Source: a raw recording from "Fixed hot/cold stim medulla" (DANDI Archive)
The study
The authors warm and cool water flowing past live larval zebrafish and ask how neurons of the medulla represent hot and cold. Optical planes were recorded one after another, each during its own run of the same roughly 18 min temperature sequence.

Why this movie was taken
It is one plane (index 3) of many from fish 71, 6 days old, nac -/-; Elavl3-H2B:GCaMP6s; it was not chosen for what it shows and may be uneventful. Single grey panel aimed at the medulla; neighbouring regions may be included. H2B:GCaMP6s sits in neuronal nuclei: each small spot is a nucleus, brighter when its neuron is active. Each frame averages 15 raw frames (6.3 s), so fast events are blurred; 171 frames, 0-1068 s, 0.893 µm pixels. Contrast is fixed, with light smoothing and no motion or bleaching correction; speckle is photon noise, the focal plane can drift, and the view may be rotated or mirrored. Approximate temperatures: 25 °C at start; cooling 44-89 s (to 22); warming 89-112 s (25), 151-177 s (30) and 202-242 s (33); cooling 334-432 s (22), then drift to 20 by 510 s; warming 510-564 s (25) and 639-672 s (30); cooling 745-822 s (27) and 875-936 s (22); warming 983-1027 s (27).

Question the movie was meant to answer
Does the brightness of nuclei in this plane change with water temperature, and if so which nuclei, where and when?

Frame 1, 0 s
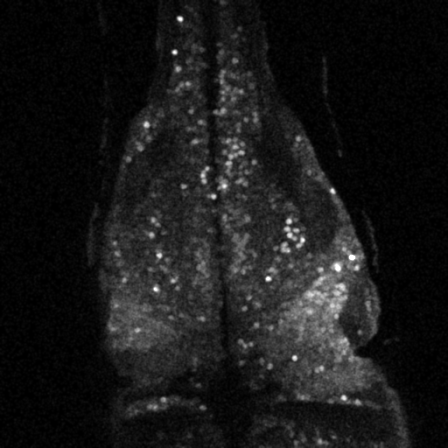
This is the hindbrain of a living zebrafish larva. Its medulla probably tapers toward the spinal cord at the narrow end, and the midbrain border probably lies at the wide end, beyond a band of densely packed small nuclei that may be cerebellar granule cells. The halves meet at a dark midline, and the dark lateral zones are probably neuropil, where axons and dendrites carry no nuclear label. The halves do not match, so the plane is probably tilted and samples different depths on each side.

When a neuron fires, calcium enters and spreads to the nucleus, where H2B:GCaMP6s brightens and then fades over seconds. In larval zebrafish, skin temperature is sensed by trigeminal and other somatosensory neurons, whose signals reach hindbrain circuits that adjust swimming. The experiment asks whether medullary neurons follow absolute temperature, its direction of change, or neither.

At 25 °C, before any change, most nuclei are dim. Brighter ones form a paramedian column in the caudal medulla, a compact lateral cluster on one side, and scattered single cells. These may be tonically active neurons, but reporter level and depth also set brightness, so one frame cannot establish activity. This is the baseline for the first cooling, at 44 s.

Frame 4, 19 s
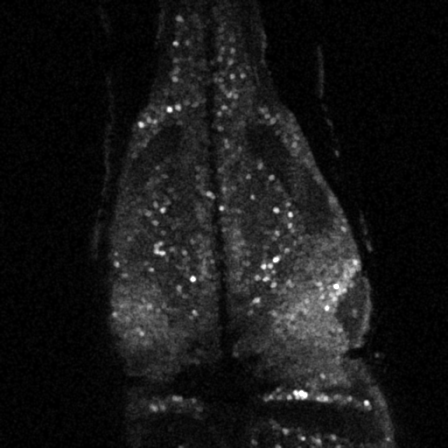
The water is still at 25 °C, and most of this change comes from the imaging plane moving through the medulla, with different neurons now being sampled. Calcium can brighten or dim a nucleus, but it cannot move tissue borders. Here the caudal neuropil has become rimmed by a row of nuclei, and the midbrain-facing edge and the dense, probably cerebellar, field have changed shape. The paramedian column has largely gone, and an oblique chain of bright nuclei has replaced the compact lateral cluster. The first two 6 s steps changed the tissue most; the step from 13 to 19 s was smaller but in the same direction, as if the tissue or focus was still settling after the step to this plane.

From 13 to 19 s many of the same nuclei persist, with modest brightness differences in the chain that could be spontaneous firing or residual drift. The 0 s frame is therefore not a valid baseline for the first cooling, and even the frames at 13-19 s are only a provisional one.

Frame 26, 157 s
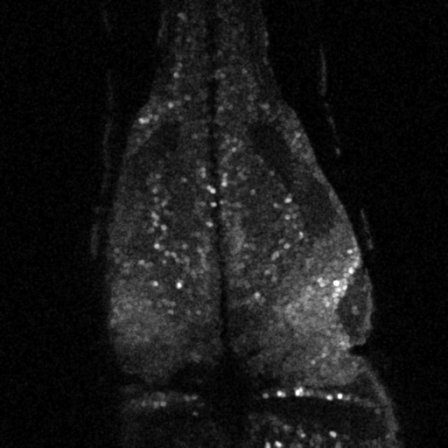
During the first cooling, many medullary neurons and the dense, probably cerebellar, field became active together. The larger dense field was already brighter by 50 s, a few seconds into the ramp at about 25 °C, and peaked at 82-88 s, near 22 °C, when nuclei brightened on both sides and into the caudal medulla. Tissue borders changed little from 63 to 88 s, so rising nuclear calcium explains this better than drift. The field also lost about half its gain by 94 s, as rewarming began and before the plane moved, so this fall is real too.

Cold input may have recruited these circuits, but a swim bout or arousal could do the same: smeared nuclei in the dense field at 63 s suggest the fish moved. One episode cannot separate cold from cooling rate or movement.

Between 101 and 107 s the plane shifted again, exposing paramedian nuclei and reshaping the midbrain-facing edge, so later dimming is partly lost focus. At 126 s, with the water steady at 25 °C and the plane still, many nuclei toward the spinal cord flashed for one frame and were dim again by 132 s, a brief volley without a thermal cause. At 157 s, just into the warming toward 30 °C, no comparable widespread brightening is visible.

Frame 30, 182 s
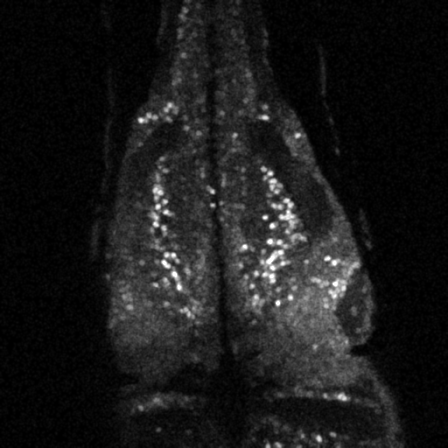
As the water warms toward 30 °C, neurons in a longitudinal column on each side of the medulla become active together. Their nuclei were mostly dim until 163 s, brightened on both sides by 170 s, faded at 176 s, then brightened more strongly and in greater number at 182 s, just after the ramp ended. Small caudolateral groups also brighten on both sides, more weakly on one, while the dense, probably cerebellar, field does not, so this is more selective than the response near the end of cooling.

Two surges about 12 s apart do not match a signal that simply follows the smooth warming. Nuclei are smeared along the body axis at 163 and 176 s, immediately before each surge, so the tissue moved and the surges probably accompanied swims or struggles. Heat probably raises the drive on these neurons, which may then fire in bursts linked to swimming; freely swimming larvae turn more and travel farther in warmer water (PMC8456632). The tail was not seen, so the link to swimming is a guess.

The midline nuclei and neuropil borders largely persist, favouring calcium over drift, although the altered midbrain-facing row at 182 s means a small focus change may contribute to the second surge.

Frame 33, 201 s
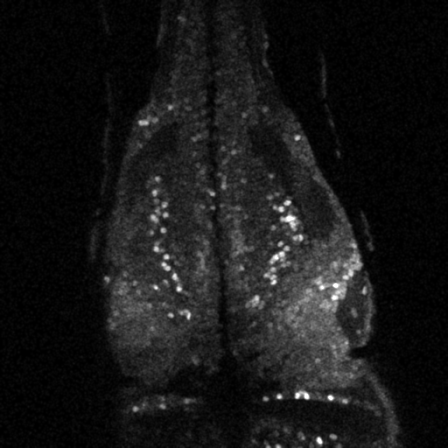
With the water held near 30 °C, the medullary response relaxes unevenly. Many neurons fall quiet while a core of each longitudinal column stays active, which probably separates cells driven by the ramp or a brief burst from cells with sustained drive. Most of the loss comes by 188 s: scattered nuclei beside the columns, the columns' caudal ends and the caudal paramedian nuclei dim, as do most of the caudolateral nuclei on both sides.

The remaining core, clearest on one side, dims only slowly from 188 to 201 s and stays above its level before the ramp. Nuclear calcium usually decays within seconds, so these neurons probably keep firing and may encode warmth itself, although only cooling can test that.

The neuropil borders hold steady through these frames, so most of the fading is real. A small focus change may still add to it: part of the opposite column's rostral chain drops out at 188-195 s and returns at 201 s, while the midbrain-facing row changes. No third column-wide surge appears, so the earlier surges remain consistent with bursts, possibly linked to swimming.

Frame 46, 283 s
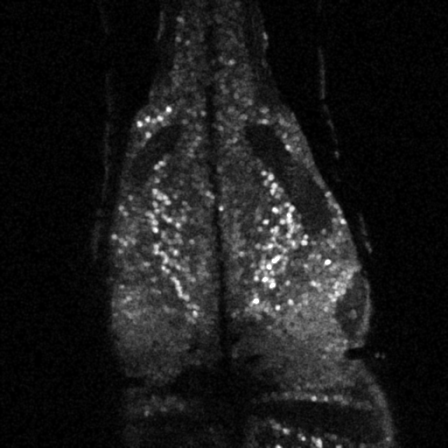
With the water warmed to about 33 °C and then held there, the medulla shows sustained column activity, more active caudolateral cells, and a late, broad surge. Both columns surge at 214 s, when nuclei smeared along the body axis show that the fish moved. Their cores stay bright throughout, and from 226 s more nuclei join the medial side of one column, which fits persistent drive by warmth. The caudolateral group on one side grows from a few bright nuclei to a cluster from 251 s, after the ramp ended. The plane begins to drift at that same moment, so slow recruitment by heat cannot be told from cells coming into focus.

By 283 s, some 40 s after the ramp, many more neurons are bright: both columns, cells medial and lateral to them, and scattered nuclei toward the spinal cord. No temperature step coincides, so sustained heat may have triggered a swim or struggle burst. Sharper neuropil borders and a changed midbrain-facing row show that the plane also moved, so some of these cells may simply have entered focus.

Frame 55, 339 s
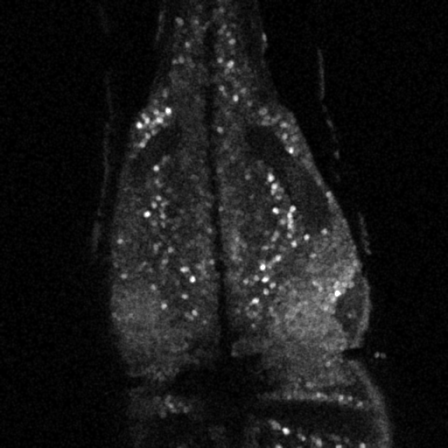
While the water stays near 33 °C, the broad surge at 283 s proves brief, but a core of warm-active neurons holds on. By 289 s many scattered nuclei and much of both columns' rostral parts have dimmed, although the tissue lies at the same depth in both frames. The loss is therefore mainly a real fall in calcium, as after a short volley. The plane then slips back by 295 s. The column cores persist to 327 s with modest fluctuations, and the caudolateral group also stays active, favouring sustained drive by heat over a response to warming alone.

By 339 s, about 5 s into cooling, the columns have thinned, especially on one side, while more caudolateral nuclei and others toward the spinal cord are bright. Some neurons may be losing warm drive as others respond to falling temperature. However, the water has barely cooled, newly visible nuclei lie beside the old column, and the dense, probably cerebellar, field and midbrain-facing edge have changed shape. The plane began to move at 327-333 s, before the cooling, and probably explains much of this exchange, so the rest of the cooling ramp is the better test.

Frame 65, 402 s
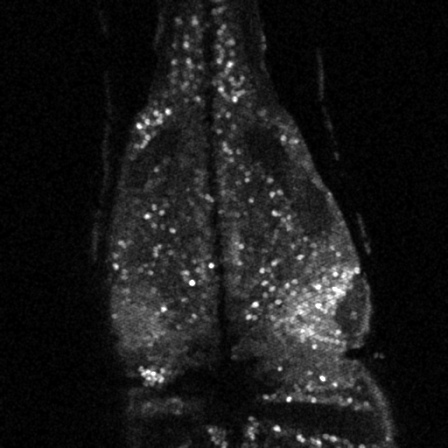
Cooling quietens the longitudinal columns and recruits a different population. The plane settles at a new depth by about 346 s, so most column nuclei now visible are not those followed through the warm hold. Even so, both columns are full at 352 s, near 30 °C, when slightly smeared nuclei hint at movement, and then fade over about 30 s, leaving only scattered bright nuclei by 402 s, at roughly 25 °C. The depth changes little during that fade, so it supports drive by warmth, on top of any brief volley. The caudolateral group on one side stays bright to 396 s while its counterpart dims, so it outlasts the columns.

As the columns fade, the larger dense, probably cerebellar, field brightens progressively from about 383 s, near 27 °C, and a compact cluster near the midbrain border of the opposite half from 371 s; more nuclei also brighten toward the spinal cord. The dense field also brightened during the first cooling, so cold or falling temperature probably recruits it, although swimming or arousal remains possible. Only slow drift accompanies this rise, which is too little to explain it.

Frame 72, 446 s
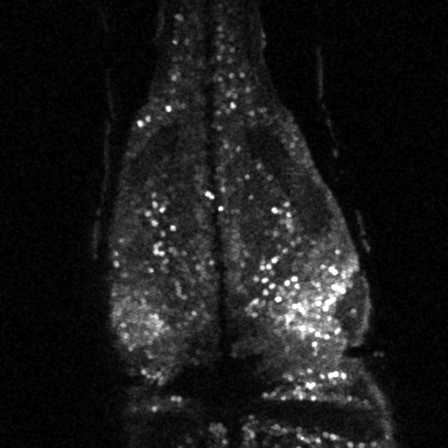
As the water reaches about 22 °C and then drifts slowly colder, activity concentrates in the rostral hindbrain. The larger dense, probably cerebellar, field keeps brightening, strands of neurons just medial to it join between 408 and 440 s, and the opposite dense field brightens last, by 440-446 s. This spread continues after the fast ramp ends at 432 s, so absolute cold or accumulated cold drive fits better than cooling rate alone, although the water is still cooling slightly.

Meanwhile the caudolateral group shrinks from 408 s to a few bright nuclei by 427 s. It held on until the water fell to about 25 °C, so these cells may be warm-driven with a lower cut-off than the columns, or their warm drive may decay slowly. Neurons toward the spinal cord also dim. The compact cluster near the midbrain border peaks at 415-427 s and fades from about 434 s, perhaps because its response is transient.

Some nuclei in both columns and a pair at the midline brighten by 427 s; at this depth these are probably cold-recruited cells separate from those of the warm hold. Midbrain-facing rows change too, so drift contributes, but broadly stable neuropil borders favour calcium for the dense-field rise.

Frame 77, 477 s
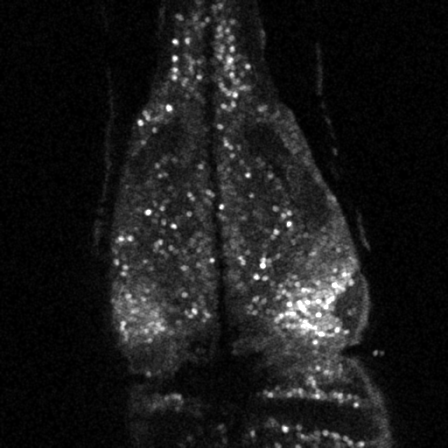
The larger dense, probably cerebellar, field stays strongly active about 45 s after the fast cooling ended, which strengthens the case for drive by cold itself rather than by cooling rate. The water is still drifting slowly colder, so a slow-cooling signal is not excluded. The opposite dense field holds a weaker, fairly steady level.

The new event is in the caudal medulla toward the spinal cord: nuclei on both sides of the midline brighten a little by 471 s, then many more by 477 s. The nearby neuropil borders barely move in this last step, favouring a calcium rise. Caudal nuclei also brightened near the end of the first cooling, so cold may eventually recruit premotor or motor circuits here, though a spontaneous swim is equally possible.

The strands medial to the larger field thin from 459 s, while lateral and rostral paramedian nuclei appear opposite. The midbrain-facing row changes simultaneously, so drift probably explains much of this exchange. One of the bright midline cells persists as the others fade.

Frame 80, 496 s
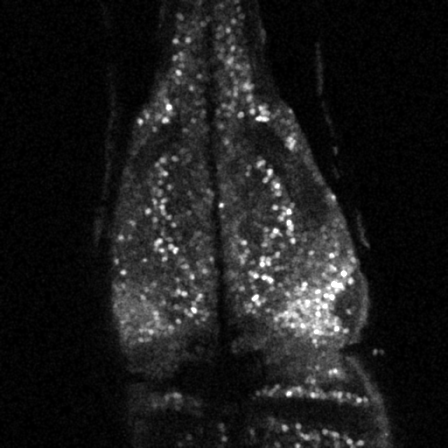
Neurons in both longitudinal columns light up abruptly while the water is still cold, near 20-21 °C and before rewarming begins at 510 s. Only scattered column nuclei are bright through 490 s; by 496 s they are joined by long chains on both sides. The plane has sat at another depth since the warm hold, and few of these nuclei coincide with the warm-active ones, so this does not show that warm cells also fire in the cold. At the present depth, though, many match nuclei that were bright at 352 s near 30 °C, so warmth cannot be the only drive on these cells. A bilateral burst without a temperature step probably reflects swimming, arousal or spontaneous premotor activity, perhaps promoted by prolonged cold.

Some column nuclei brighten in place and one midline cell persists, favouring a real calcium rise. Several paramedian nuclei disappear in the same step and the midbrain-facing row changes, so a small focus shift, perhaps from movement, probably reveals some of the chain.

A caudolateral group begins with one nucleus at 484 s and becomes a cluster by 496 s. The larger dense, probably cerebellar, field stays active, while its counterpart weakens, so sustained cold drive may now be uneven.

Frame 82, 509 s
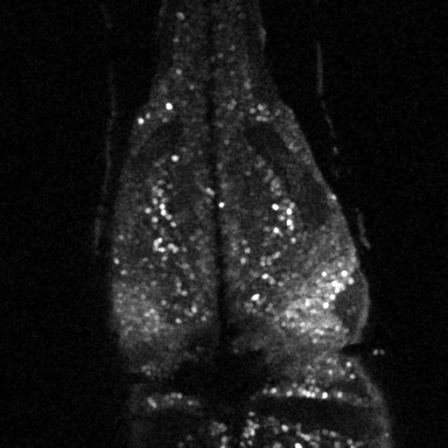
The burst dies away while the water is still near 20 °C, so the loss cannot be a response to rewarming, which has yet to begin. It fades unevenly: nuclei toward the spinal cord dim at 503 s and are mostly faint by 509 s, whereas both columns are still full at 503 s and lose their caudal ends by 509 s, along with one caudolateral cluster. This stepwise fade over seconds suits nuclear calcium decaying after a brief volley, perhaps a swim or arousal, that lasted longer in the columns.

Mid-column cores on both sides stay bright, as do the midline cell and two caudolateral nuclei on the opposite side, so these neurons probably keep firing after the others stop.

The larger dense, probably cerebellar, field also dims, mostly medially, while its lateral edge holds. Some of its activity at 496 s was therefore probably the burst riding on cold drive. New nuclei at the midbrain border and beside the midline show that a little drift contributes.

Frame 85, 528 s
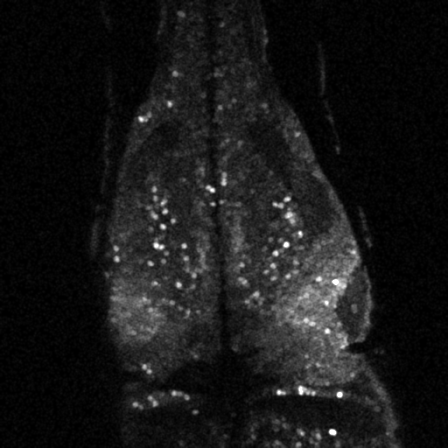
As rewarming begins, the larger dense, probably cerebellar, field loses activity, as expected if cold drove it. Its many bright nuclei are still present at 515 s, but by 521 s only a few stand out from a diffuse glow. The opposite field changes little, however, and the biggest step coincides with a plane shift: midbrain nuclei drop out, the lateral pocket enlarges and diffuse paramedian bands appear. From 521 to 528 s the borders are steadier and the larger field dims only slightly, so loss of cold drive is plausible but not yet shown.

The compact cluster near the opposite midbrain border, quiet since about 460 s, brightens again at 515-521 s and fades by 528 s. It may answer the turn from cooling to warming, or the plane may have swept past it.

Column nuclei and a midline pair remain bright on both sides, but after the shift most of the column nuclei are probably different cells, so they do not show the burst outlasting 30 s. The oblique row beside the larger field, clear from 515 s, probably also comes partly from new cells entering focus.

The plane shifted in the same direction soon after the rewarming at 89 s and in the opposite direction around the start of cooling at 334 s, so the changing water temperature may itself move the tissue or mount, mimicking a thermal response.

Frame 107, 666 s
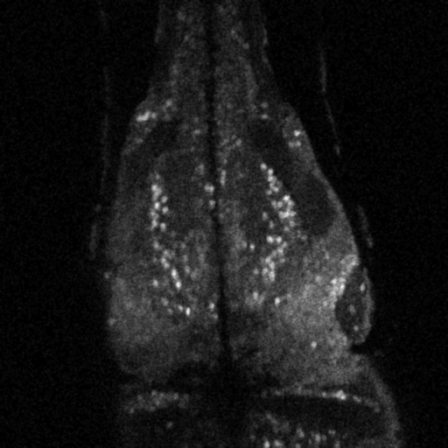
Warming reverses the cold pattern: the dense, probably cerebellar, fields quieten and the longitudinal columns take over. By 553 s, near 24 °C, both fields have lost many of their bright nuclei, including the opposite field that had not changed at 528 s. The plane held its depth over this time, so the fade is real, and the fields stay mostly diffuse afterwards, which strengthens the case that cold drove them.

At about 25 °C the columns also fade and stay low until 635 s. At 641 s many column nuclei light up on both sides, when the ramp toward 30 °C has barely begun, and largely dim again by 654 s, so this was probably a spontaneous or swim-linked burst. From 660 s, approaching 30 °C, the columns form dense chains reaching farther caudally, and caudolateral nuclei brighten on both sides. The plane lies at the depth of the first warming and many of the same column nuclei return, which supports warm drive, though not exclusive tuning.

Nuclei are smeared along the body axis at 660 and 666 s, so the fish was moving, and part of this surge may be linked to a swim rather than to warmth alone. No comparable shift in depth accompanies it.

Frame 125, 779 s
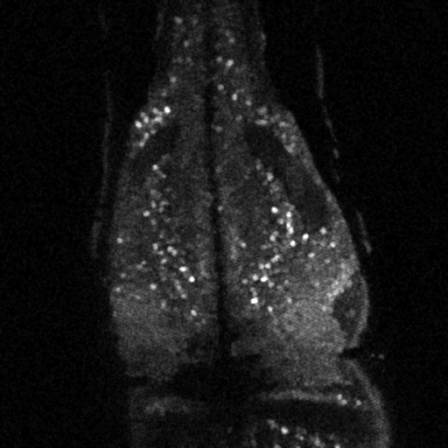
With the water held at 30-31 °C, the neurons of both longitudinal columns stay active for over a minute. Many of the same nuclei remain bright from 685 to 760 s, again favouring sustained warm drive over a response to the ramp. Movement recurs too: nuclei are smeared at 698 s, when both columns briefly brighten. The caudolateral group on one side gains cells by 741 s, just before cooling starts, and keeps growing. It also grew late in the 33 °C hold, but both times in step with a slow drift of the plane, so heat integration is not established.

Between 767 and 779 s, partway through cooling toward 27 °C, the plane shifts as it did around 339 s. The columns keep much the same overall brightness, but other nuclei beside the old chains now carry it; the opposite caudolateral group has filled in, nuclei toward the spinal cord are brighter, and the lateral pocket has shrunk. With the water still above 29 °C, this exchange is better explained by the plane moving than by neurons switching.

Some nuclei at the dense fields' edges brighten during the hold, from 685 s on one side, so not all cells there are driven only by cold.

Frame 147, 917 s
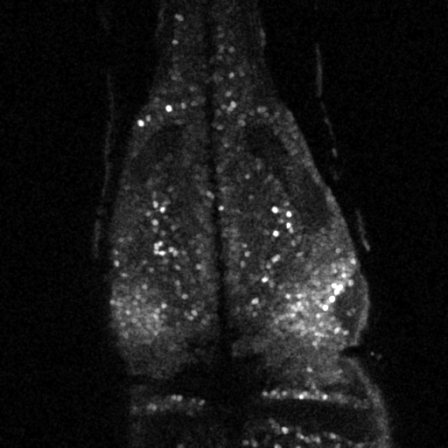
The larger dense, probably cerebellar, field is recruited by cold a third time, and this round helps separate cold from falling temperature. Its interior stays mostly diffuse while the water cools from 31 to 27 °C and during the drift to 26 °C, then individual nuclei emerge by 892 s, near 25 °C. By 917 s, near 23 °C, both fields are bright, strongest along the larger field's lateral edge. The two ramps are nearly equally fast, so cooling alone is not enough and a threshold near 25 °C is likely. The plane holds its depth throughout, favouring calcium.

At that steady depth the columns thin by 823 s as the water cools, but many nuclei on both sides brighten at 842 s with no temperature step and mostly dim by 854 s, probably another swim-linked or spontaneous burst. Mid-column cores brighten again by 917 s, so the column cells at this depth do not report warmth alone.

Both caudolateral groups fade, one to two bright nuclei, as the water falls through 26-25 °C, consistent with waning warm drive. The compact cluster near the midbrain border, so bright in the previous cooling, stays dark.

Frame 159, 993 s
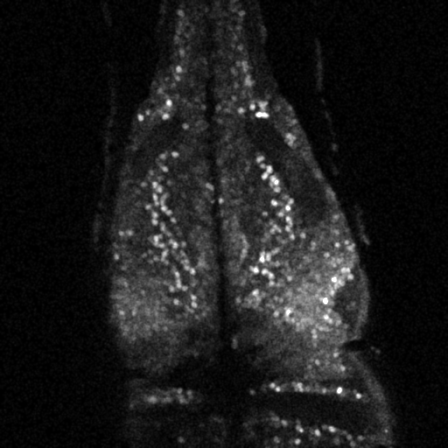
As warming begins, neurons of both longitudinal columns become active in long chains, although the water has reached only about 23 °C. A few chain nuclei were already emerging at 967-980 s, but most appear by 993 s, with caudolateral clusters on both sides. Slightly smeared nuclei at 987 s suggest the fish moved just before, and many of the chain nuclei are those of the 496-503 s burst rather than those of the warm holds. A brief volley, perhaps a swim triggered by the turn to warming, therefore fits better than steady warm drive. The plane has only begun to shift, so focus adds a little.

Before that, the dense, probably cerebellar, fields stayed active from 936 to 980 s while the water drifted from 22 to 20.5 °C, about as slowly as in the earlier cold hold, again favouring drive by cold over fast cooling. They were already fading by 987-993 s, before the plane moved far. Many scattered and caudal nuclei surged at 942 s, then mostly dimmed by 955 s, probably a brief swim- or arousal-linked volley. Mid-column cores persisted throughout the cold; these are mostly not the nuclei seen in warm water, so they look like a separate, cold-active set.

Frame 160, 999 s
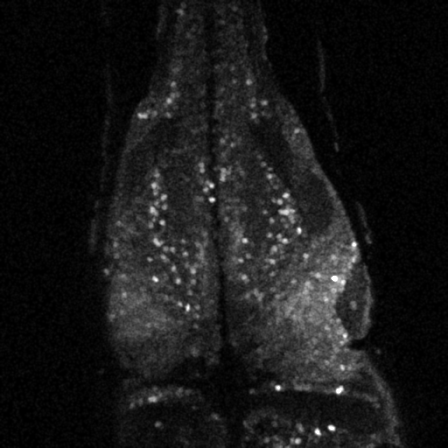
Most of this change is probably the medulla moving through the focal plane as the water warms through about 24 °C, with some neuronal activity fading as well. Within one 6 s step, the largest structural jump in the recording, both longitudinal columns lose much of their chains, most clearly the caudal and rostral ends beside the larger dense, probably cerebellar, field. Bright nuclei remain in mid-column, but probably belong to other cells now in view. Decay of the brief volley at 993 s would add to the loss.

Several paired nuclei appear along the midline, and scattered cells replace parts of the rostral chains, as expected if different neurons entered focus. The larger field keeps a diffuse glow but loses most of the distinct nuclei on its lateral edge. Loss of cold drive, already under way at 987-993 s, could contribute, but the lateral pocket enlarges and the midbrain-facing rows change simultaneously. The same shift accompanied rewarming at 107 and 521 s, supporting a tissue movement linked to the turn from cooling to warming, which can mimic cold cells switching off.

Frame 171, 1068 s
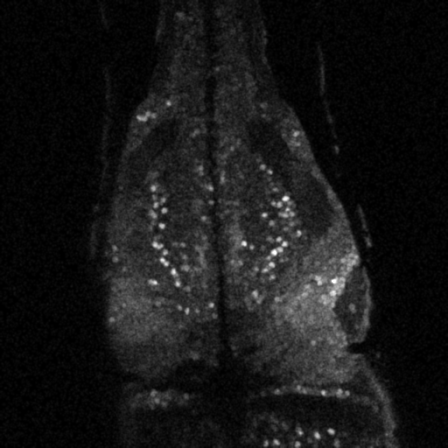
At about 27 °C, the medulla settles toward warm-state activity: both column cores stay active while the dense, probably cerebellar, fields remain mostly diffuse. Near the end of the ramp, at 1030 s, more column nuclei and scattered cells toward the spinal cord brighten together. Most of the caudal cells dim by 1043 s, but the column beside the larger field stays bright before easing by 1055-1068 s. The plane holds its depth after 999 s and the column nuclei are largely those of the earlier warm holds, so a brief swim- or arousal-linked volley on top of warm drive explains this better than focus.

The larger field has lost most interior nuclei, consistent with waning cold drive, yet a cluster on its lateral edge persists, so those cells are not purely cold-driven. Midline nuclei gradually fade, and one caudolateral group keeps a few bright cells.

Across the recording, cold repeatedly recruited the dense fields and warmth strengthened the columns. The column cores that fired in the cold lay at another depth and were mostly different nuclei. No single column cell could be followed through both warm and cold, so exclusive thermal tuning remains unproven.

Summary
Skin temperature sensors, known from other work, relay heat and cold to hindbrain circuits that adjust swimming. Here, H2B:GCaMP6s brightening reports calcium rising in neuronal nuclei as cells fire. Two populations dominated in turn. Neurons in paired longitudinal columns became active during warming to 30 °C (170-182 s), kept firing through the 33 °C hold, faded at 25 °C (to 635 s) and filled again near 30 °C (660-760 s). The dense, probably cerebellar, fields brightened in the cold: briefly at 50-94 s, strongly from 383 to about 515 s, and again from 892 to 987 s. Caudolateral neurons were bright in warm water and faded once it cooled to about 26-25 °C. Brief, broad volleys, as at 283, 496, 842 and 942 s, crossed these states without a matching temperature step. The tissue also jumped between two depths, moving one way soon after rewarming began (107, 521, 999 s) and back around cooling onset (333-346, 767-779 s), so many gains and losses at those moments were different cells entering or leaving the plane.

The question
Yes for populations, not yet for single cells. Compared only at one depth, both dense fields brighten as the water cools (correlation with temperature about -0.87 and -0.80), mainly below 25 °C, and two other planes of the same fish repeat this. At the other depth, both columns brighten with warmth (0.56 and 0.74). These effects therefore survive the plane shifts. Both persist through holds and slow drifts, so absolute temperature probably matters more than its rate of change. Bright column nuclei seen in warm and in cold water overlap little more than chance, because they lie at different depths. The columns that lit at 496 s and the cores active in the cold were thus mostly not the warm-active cells, and at that depth column activity was higher in both warm and cold water than near 25 °C. The 0 s frame is not a usable baseline. Volume imaging and behaviour are needed to follow one cell through the whole sequence.

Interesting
1. The dense fields may have a cold threshold near 25 °C: interior nuclei stayed quiet while the water cooled from 31 to 27 °C, then emerged near 25 °C by 892 s on a ramp of almost the same speed. If granule cells, they may carry thermal or motor context to the cerebellum. Confidence is high for cold recruitment, moderate for a threshold, since the field began to rise nearer 27 °C at 383 s. Slow steps in varied order, with a granule-cell marker, would test this.

2. Caudolateral neurons look warm-active with a low cut-off: with depth steady they stayed bright to 396 s, after the columns had faded, and shrank by 427 s, then repeated this between 830 and 917 s. Their growth late in the warm holds (from 251 and 741 s) followed a drift of the plane, so heat integration is not shown. Confidence is moderate for warm activity. Warm pulses of different lengths, imaged in volumes, would separate integration from drift.

3. Broad volleys arose in both heat and cold, and tissue smeared along the body axis just before or during several column surges (163, 176, 214, 660-666, 987 s). This suggests a shared premotor or arousal output that either extreme may promote. Confidence is moderate to high that calcium rose, moderate that movement accompanied it, low on cause. Simultaneous tail recording, then paralysis with motor-nerve recording, would separate motor activity from movement artefact.

